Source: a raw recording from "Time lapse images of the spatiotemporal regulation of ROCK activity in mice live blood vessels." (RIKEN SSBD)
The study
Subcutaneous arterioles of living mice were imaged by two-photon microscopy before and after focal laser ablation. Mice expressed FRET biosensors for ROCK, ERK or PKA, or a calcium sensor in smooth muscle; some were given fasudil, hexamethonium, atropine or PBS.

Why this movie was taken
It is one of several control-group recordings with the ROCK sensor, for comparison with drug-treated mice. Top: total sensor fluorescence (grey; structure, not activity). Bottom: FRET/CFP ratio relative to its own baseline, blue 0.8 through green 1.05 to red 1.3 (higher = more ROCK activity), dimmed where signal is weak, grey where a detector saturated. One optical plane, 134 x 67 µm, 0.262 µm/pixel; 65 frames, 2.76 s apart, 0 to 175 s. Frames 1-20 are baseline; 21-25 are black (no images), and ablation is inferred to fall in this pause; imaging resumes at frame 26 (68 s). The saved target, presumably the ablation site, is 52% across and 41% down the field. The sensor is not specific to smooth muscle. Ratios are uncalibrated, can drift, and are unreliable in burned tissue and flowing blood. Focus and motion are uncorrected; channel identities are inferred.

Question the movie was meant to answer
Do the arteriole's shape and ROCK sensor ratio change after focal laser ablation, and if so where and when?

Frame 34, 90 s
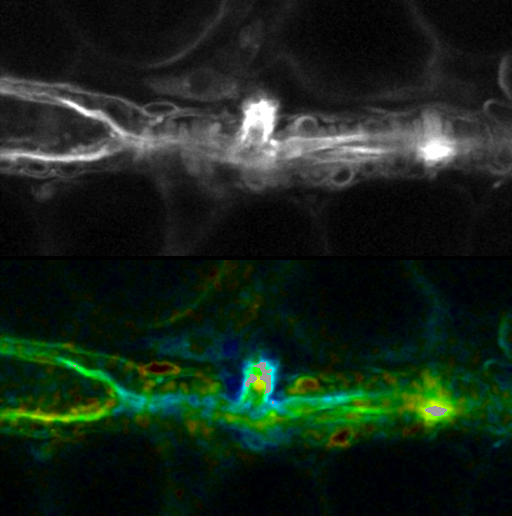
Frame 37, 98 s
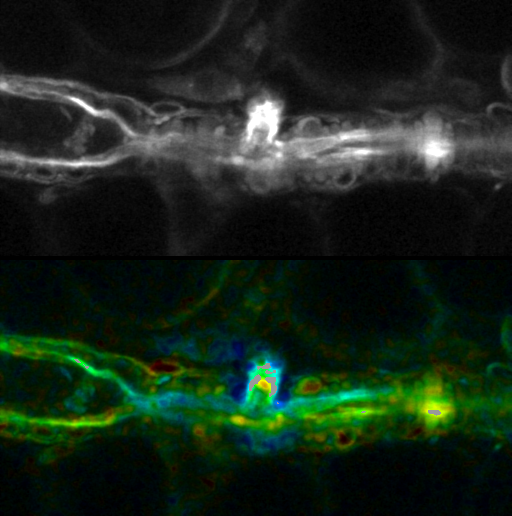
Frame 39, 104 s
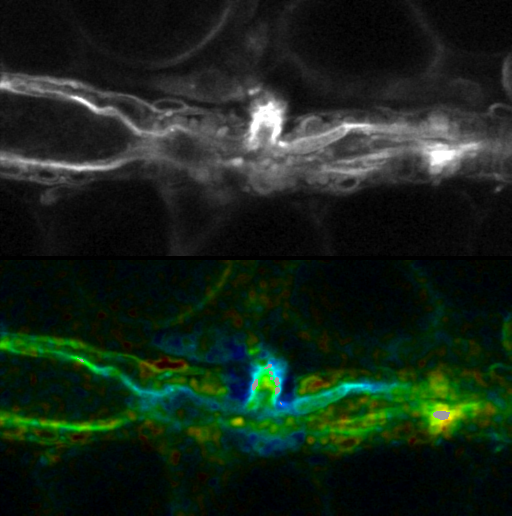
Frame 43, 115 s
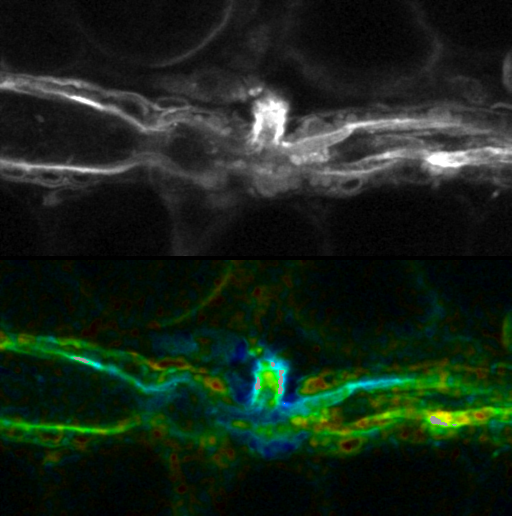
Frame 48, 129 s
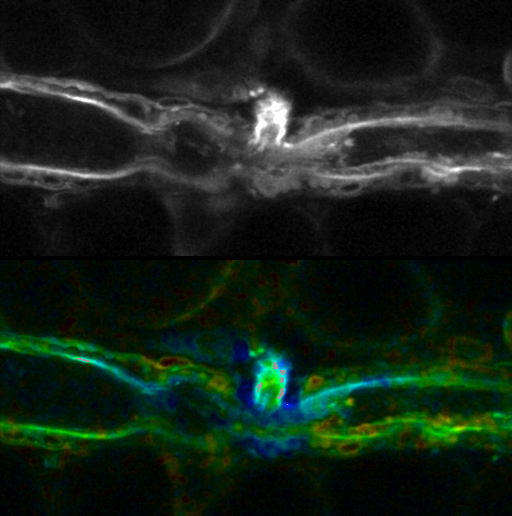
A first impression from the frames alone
One-sided, slowly deepening fall of the sensor ratio along the injured wall's lining. Seen: the upper lining declines over about a minute to about 0.92 beyond the burn and 0.95 on the neck side, tens of micrometres from the burn, while the lower lining at the same positions stays above baseline. Both linings are stretched by the same refilling lumen, so stretch alone does not explain the difference. A slow fall does not fit a single bleaching event well. Inference: a signal or loss of viability may pass cell to cell along the injured endothelium, or a diffusing injury product may lower the ratio. Changed optics above the upper wall is a dull alternative.

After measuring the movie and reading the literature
Injured artery lining loses sensor signal in patches
After a laser burn on one side of a small artery in a living mouse, the inner lining on that side lost sensor ratio over tens of micrometres while the opposite lining did not, but this record cannot say whether a fixed group of damaged cells or a slow spread along the lining caused it.

What could not be tested comes first: there are no separate channels, no dead sensor, no viability dye and no label for endothelium or cell borders. The test of whether the change travels did not decide.

What is seen is solid. When this burned arteriole refills, the lining on the burned side has a lower ROCK-sensor ratio than the lining opposite, on both flanks (2 of 2). The difference went from +0.01 to -0.17 on the right and +0.02 to -0.12 on the left, against baseline scatter near 0.01. The far ends did not take part. Distant tissue rose from 0.97 to 1.05, so the opposite lining's rise is largely field-wide. Some of the fall came before the lumen reopened.

Across five testable movies, 6 of 10 flanks fall clearly beyond the burn, reaching from about 16 to 50 micrometres. The fall is clear in three of these movies, all controls; one PBS flank dips by 0.05 and neither fasudil flank falls. With one movie each, no drug effect can be claimed.

I favour a limited group of injured or bordering lining cells (about 45%). Two of the four longest flanks have a sharp, nearly steady edge: right in the main movie and left in 191229_3c. In 191229_3c the lining fell in 6 of 6 segments while wall 3.4 micrometres outside it changed by -0.004 to +0.055, which argues against optics and a freely diffusing product. In the main movie the same comparison is clean at only one place; elsewhere the outer wall follows field drift or rises less.

Evidence against this reading is real. The main left flank is graded, and its threshold moves outward at 0.13-0.24 micrometres per second after frame 46. The right edge creeps 2-3 micrometres, and over frames 39-65 fits better with some motion. In 191229_3c a right-hand stretch drops late, as the vessel reopens. A zone deepening in place can also move a threshold, and fits of fixed and moving zones came within a few BIC units on the left, though the method found a simulated front easily. Slow spread keeps about 30%.

The display is a smoothed, colour-coded single plane without motion correction. Motion and layer changes could create parts of the early time course and the late step, and a one-channel bleach could add to the early fall; they do not readily explain a lasting one-sided difference. Whether ROCK activity falls is untested. The source paper was not found. The closest opened work, PMC13738708, shows spreading calcium but confined membrane damage signals around a laser-wounded endothelial cell; a falling ROCK-sensor ratio is what remains unreported in what I could read.

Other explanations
1. Spread along the lining, cell to cell or by slow recruitment (about 30%). For: left threshold moves outward; right edge creeps; late step in 191229_3c right. Against: a graded zone deepening in place also moves a threshold, and the model test cannot tell; two edges are nearly steady; reach varies from 0 to about 50 um.
2. Freely diffusing injury product (about 8%). For: mostly strongest near the burn. Against: sharp edges on 2 flanks; the adjacent outer wall does not fall with the lining. Cells could differ in sensitivity, so not excluded.
3. Bleaching of the acceptor by ablation light (about 7%). For: part of the fall is present early. Against: it goes on deepening; total brightness is preserved, though that is a weak test of one channel.
4. Plane change or mixed layers on refilling (about 7%). For: large motion in frames 26-45, and wall cells outside the lining may not be the same cells before and after. Against: wall sideways shift is within about 2 px after frame 45 while the difference persists.
5. Optics of burned material (about 3%). Against: the wall next to the lining at the same x does not fall; it occurs in a lower-wall burn too (191212_4a).
Field-wide drift (+0.08) has the wrong sign for the fall. It explains most of the apparent rise in the main movie's outer wall: +0.09 to +0.11 at x330-400 and only about +0.03 on the near left. Only x300-330 (0.957->1.125) clearly exceeds it.

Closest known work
Nearest opened: PMC13738708 (abstract and significance only). Laser injury of single endothelial cells; calcium wave ends about 200 um away, first ring of neighbours responds distinctly, phosphatidylserine exposure stays in the wounded cell, vasoconstriction in vivo. Same: spreading and confined endothelial responses to a focal wound. Differs: no ROCK readout in its abstract. Left as new: a lower ROCK-sensor ratio in the burned-side lining over 0-50 um.
PMC11548655 (opened, passages): a different ROCK sensor in fibroblasts; ionomycin raises it, EGTA lowers it, so calcium alone would predict the opposite sign, in another cell type.
PMC2672938 (opened, passages): ECFP and EYFP fluorescence fall below pH 7.4; a lead for a pH artefact only.
PMC11406265 (opened, keyword search without match): laser injury of brain capillaries constricts upstream vessels; abstract reports no ROCK ratio.
PMC6125323 (not opened): histamine and thrombin activate RhoA in cultured endothelium.

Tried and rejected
My first reading that the edge was stationary on the right and the wall outside rose everywhere was too strong: the edge creeps 2-3 um and most of the outer-wall rise equals field drift. My first statement that PBS and fasudil linings were flat or up was wrong for the PBS left flank. Left edge fits were unstable in frames 35-48. Time constants per distance were too uncertain for a delay test. In 191212_4a the baseline lining is saturated, so edge speed could not be measured (n=0); 191229_3c right had too few crossings (n=2-4). Fixed-versus-moving model fits did not decide on the left. Only composite displays exist, so CFP and FRET were not separated.

